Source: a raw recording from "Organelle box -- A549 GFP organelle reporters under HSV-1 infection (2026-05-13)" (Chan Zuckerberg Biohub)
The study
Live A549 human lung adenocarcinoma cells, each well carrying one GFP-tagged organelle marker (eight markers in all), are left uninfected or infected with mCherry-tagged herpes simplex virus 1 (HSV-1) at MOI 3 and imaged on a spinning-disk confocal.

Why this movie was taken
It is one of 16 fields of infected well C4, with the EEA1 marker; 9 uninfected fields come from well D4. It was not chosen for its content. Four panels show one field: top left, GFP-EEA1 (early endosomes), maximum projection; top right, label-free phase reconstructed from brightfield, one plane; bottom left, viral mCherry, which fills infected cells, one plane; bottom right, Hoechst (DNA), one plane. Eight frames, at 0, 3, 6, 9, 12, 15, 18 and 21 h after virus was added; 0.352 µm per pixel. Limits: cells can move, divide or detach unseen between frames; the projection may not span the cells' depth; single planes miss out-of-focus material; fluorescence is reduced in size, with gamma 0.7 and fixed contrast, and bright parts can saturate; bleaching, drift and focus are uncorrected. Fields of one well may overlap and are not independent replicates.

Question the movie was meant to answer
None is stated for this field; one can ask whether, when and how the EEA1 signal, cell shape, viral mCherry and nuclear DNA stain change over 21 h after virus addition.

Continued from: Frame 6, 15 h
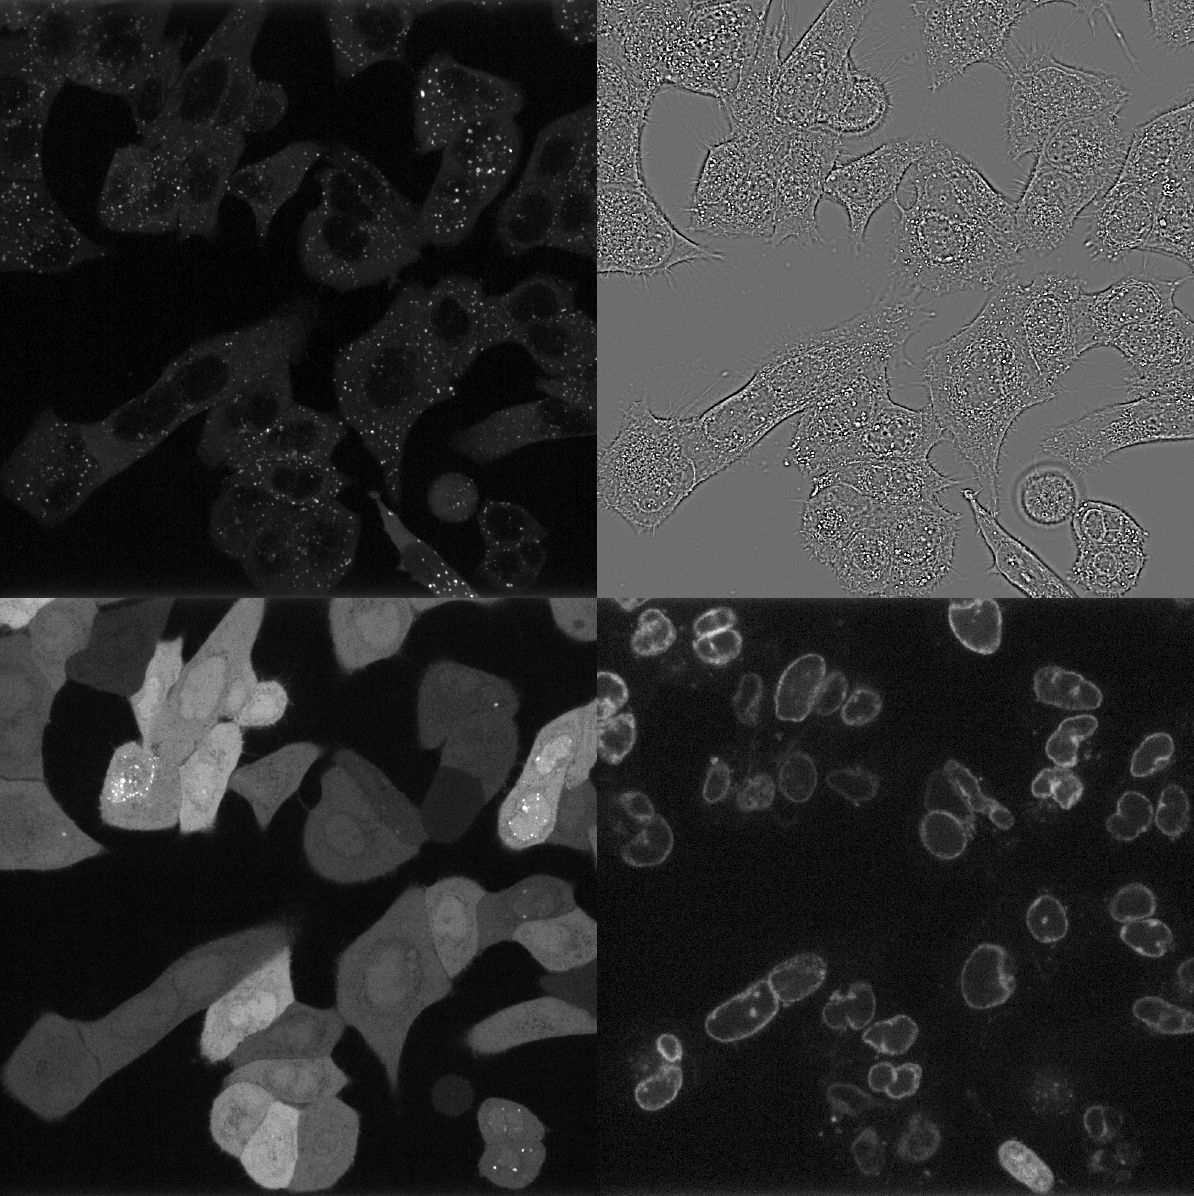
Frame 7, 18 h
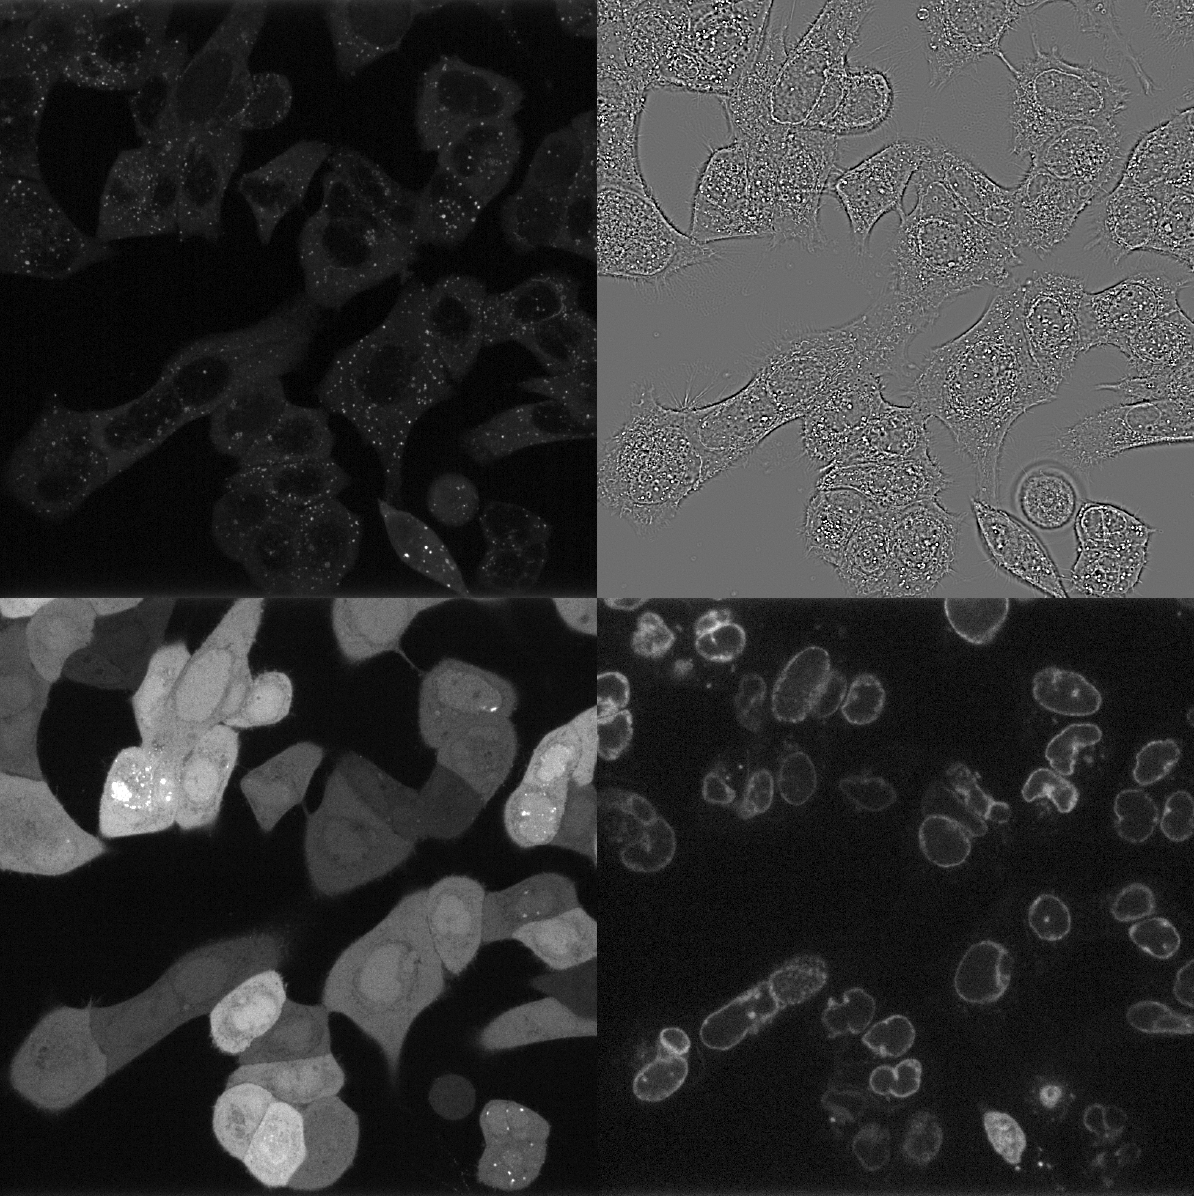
Late infection is now deepening rather than spreading: viral expression rises in cells already positive, and assemblies grow. In the speckled cell of the upper-left cluster, mCherry specks have enlarged into a bright mass, probably by merging or continued accumulation, with more beside it. The formerly dim cell beneath it has brightened along with it and the two still share nearly one level with no border, so their fusion remains possible. In the elongated group, however, the end cell is now brighter than its long neighbour across a sharp border, which argues that those two have not mixed.

The late-starting upper-right pair gained mCherry while losing most of its large EEA1 spots, so the decline reaches late starters as their expression rises. Across the cells, bright spots are now below a tenth of their starting density, while uninfected fields imaged alike keep most of theirs; endosomes are therefore probably fragmenting or shedding EEA1 as infection advances, with bleaching and focus only contributing.

The large rim-bound nucleus in the upper-left cluster keeps swelling, to about 280 µm² in cross-section, consistent with expanding viral compartments. The brightest cell beside the elongated group has contracted into an oval. The weakly positive round cell now shows a compact Hoechst body, suggesting chromatin condensation and dying, unless its nucleus moved into focus. The spindle cell remains mCherry-negative with a filled nucleus.

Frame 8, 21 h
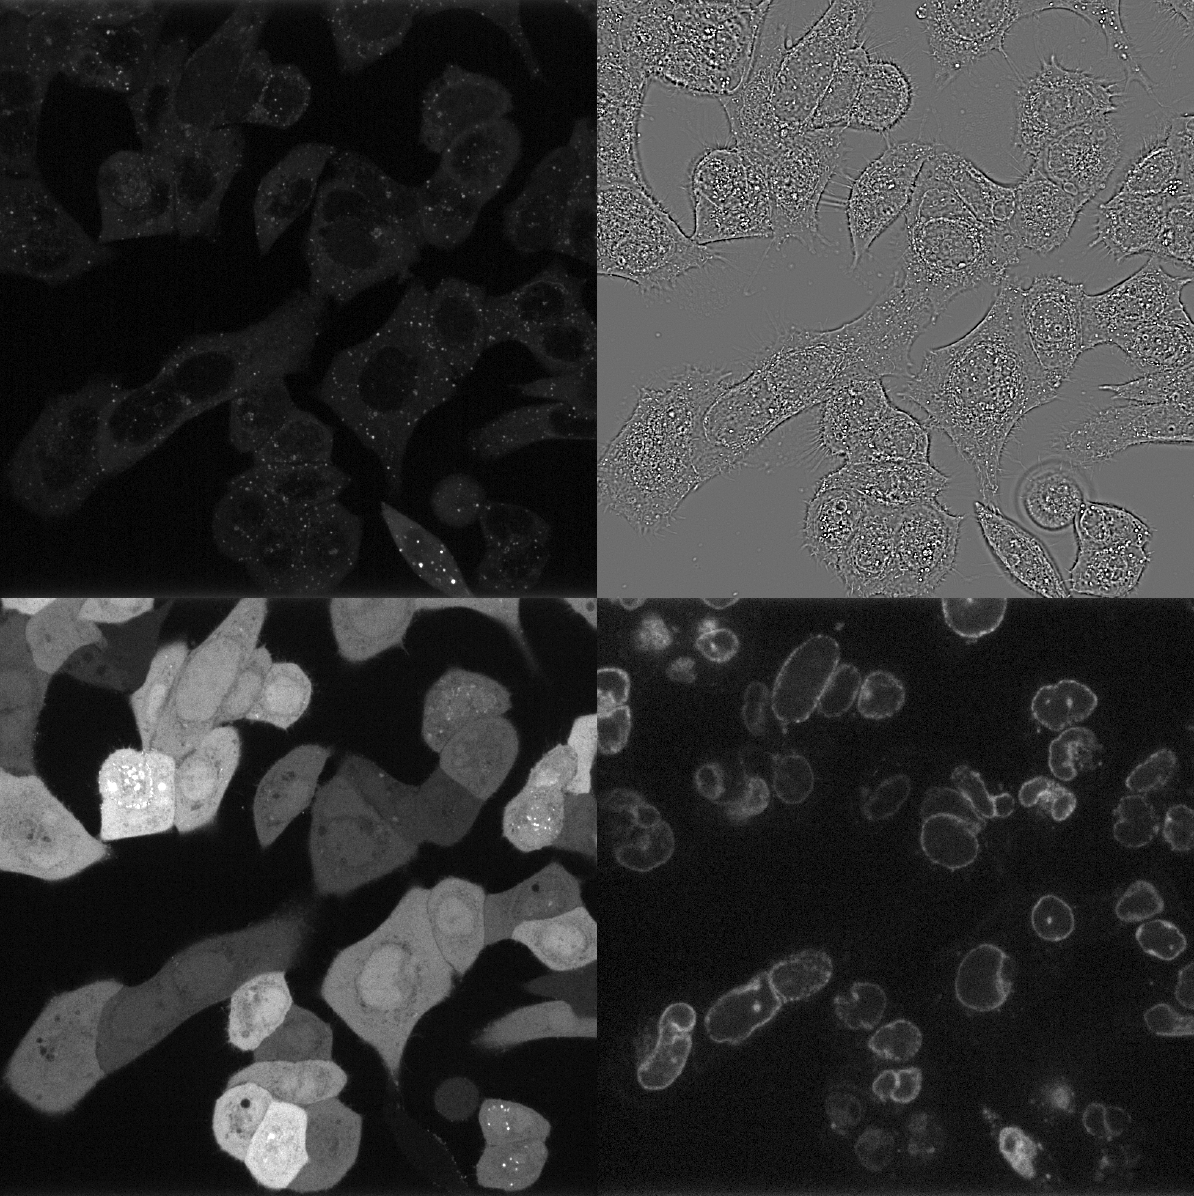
By 21 h, late infection is reorganising living, still-adherent cells rather than visibly destroying the islands. Viral assemblies keep spreading: the upper-right cell that had one bright mCherry deposit now has many specks, while the large mass in the upper-left speckled cell appears as separate bodies, so merging was not one-way, or focus has shifted. That cell is now brighter than its right-hand neighbour across a sharp border, so those two remain separate. The formerly dim cell beneath it still shares nearly its level with no border, and two nuclei lie within the one bright outline, which keeps fusion of that pair likely but unproven.

The swollen nucleus of the same cluster reaches about 320 µm² in cross-section, and several others have also enlarged, though not all. Several infected cells contain round mCherry-free holes, mostly in the cytoplasm with one large hole overlying a nucleus, probably vacuoles or lipid droplets.

EEA1 puncta are small, sparse and dim in nearly all infected cells, so vacuoles need not be early endosomes. Uninfected fields keep their bright puncta to 21 h with only modest dimming, so most of this loss goes with infection.

The spindle cell differs: it keeps large, bright EEA1 spots, little changed since 15 h. Its chromatin has become patchy, with only a trace of mCherry, suggesting late infection or stress. The round cell persists, but its Hoechst body is now blurred, leaving its death unproven.

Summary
Early endosomes receive cargo from the plasma membrane, and EEA1 helps them fuse. HSV-1 delivers its DNA to the nucleus, where viral transcription and replication remodel the host's space. At 0 h the A549 cells form a spread sheet with many small EEA1 puncta and no detectable mCherry. By 3 h some edges retract, many puncta look slightly coarser and one pair of cells has barely detectable mCherry; by 6 h the sheet has broken into islands. mCherry is detectable over about a quarter of the cell area at 6 h, four fifths at 9 h and nearly all at 12 h, at very unequal levels, probably reflecting viral dose and timing. Chromatin becomes thin and rim-bound, clearly in some cells at 6 h and in most by 12 h, consistent with expanding replication compartments, and some nuclei then swell. From 9 to 21 h mCherry specks appear and multiply, while bright EEA1 puncta nearly vanish. Some neighbours lose their mCherry border, so a few may fuse. Some contracted cells respread, and most cells remain attached at 21 h, several containing mCherry-free holes.

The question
With the uninfected fields this is largely answered. The order is clear: retraction from 3 h, mCherry in one pair at 3 h and widely from 6 h, near-complete spread by 12 h, continued brightening to 21 h. Cell cover falls from about 85% to the low 50s, while three uninfected fields spread. Hollow, rim-stained nuclei make up about a quarter at 6 h and over half from 12 h, but stay below about a tenth in those controls, so focus is not the main cause. EEA1 puncta coarsen slightly at 3 h; bright spots then fall from about 34 per 1000 µm² at 0 h to 25 at 6 h, 9 at 12 h and under 2 at 21 h. The controls still have about 27–30 at 21 h, with modest dimming, and at 9 h the loss is graded with mCherry among cells of this field. EEA1 loss is therefore associated with infection and not explained by bleaching alone. Early retraction mostly precedes detectable mCherry, so whether virus or inoculum drives it is open. Each condition is one well, so replicate wells and cell-by-cell tracking are needed.

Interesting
1. Bright EEA1 puncta disappear in step with viral expression while the diffuse EEA1 pool barely differs between cells at 9 h. EEA1 may detach through loss of PI3P or Rab5 activity, or endosomes may shrink or be consumed in viral envelopment; other work instead describes early endosomes gathering beside the nucleus and later spreading again (PMC7948757). The spindle cell, nearly mCherry-free with large bright spots at 21 h, fits. Confidence in the association is high, in the mechanism low; test with PI3P and Rab5 sensors.

2. The upper-right group has rim-bound chromatin at 12 h with barely detectable mCherry. Nuclear remodelling may precede strong reporter expression. Confidence is moderate; image viral DNA or ICP8 with nuclear z-stacks.

3. mCherry bodies multiply from 9 to 21 h in some cells but not in equally bright neighbours. They could be viral assemblies, aggregates or lysosomes retaining acid-stable mCherry. Their presence is secure, their identity unknown; test with capsid and LAMP1 labels plus electron microscopy.

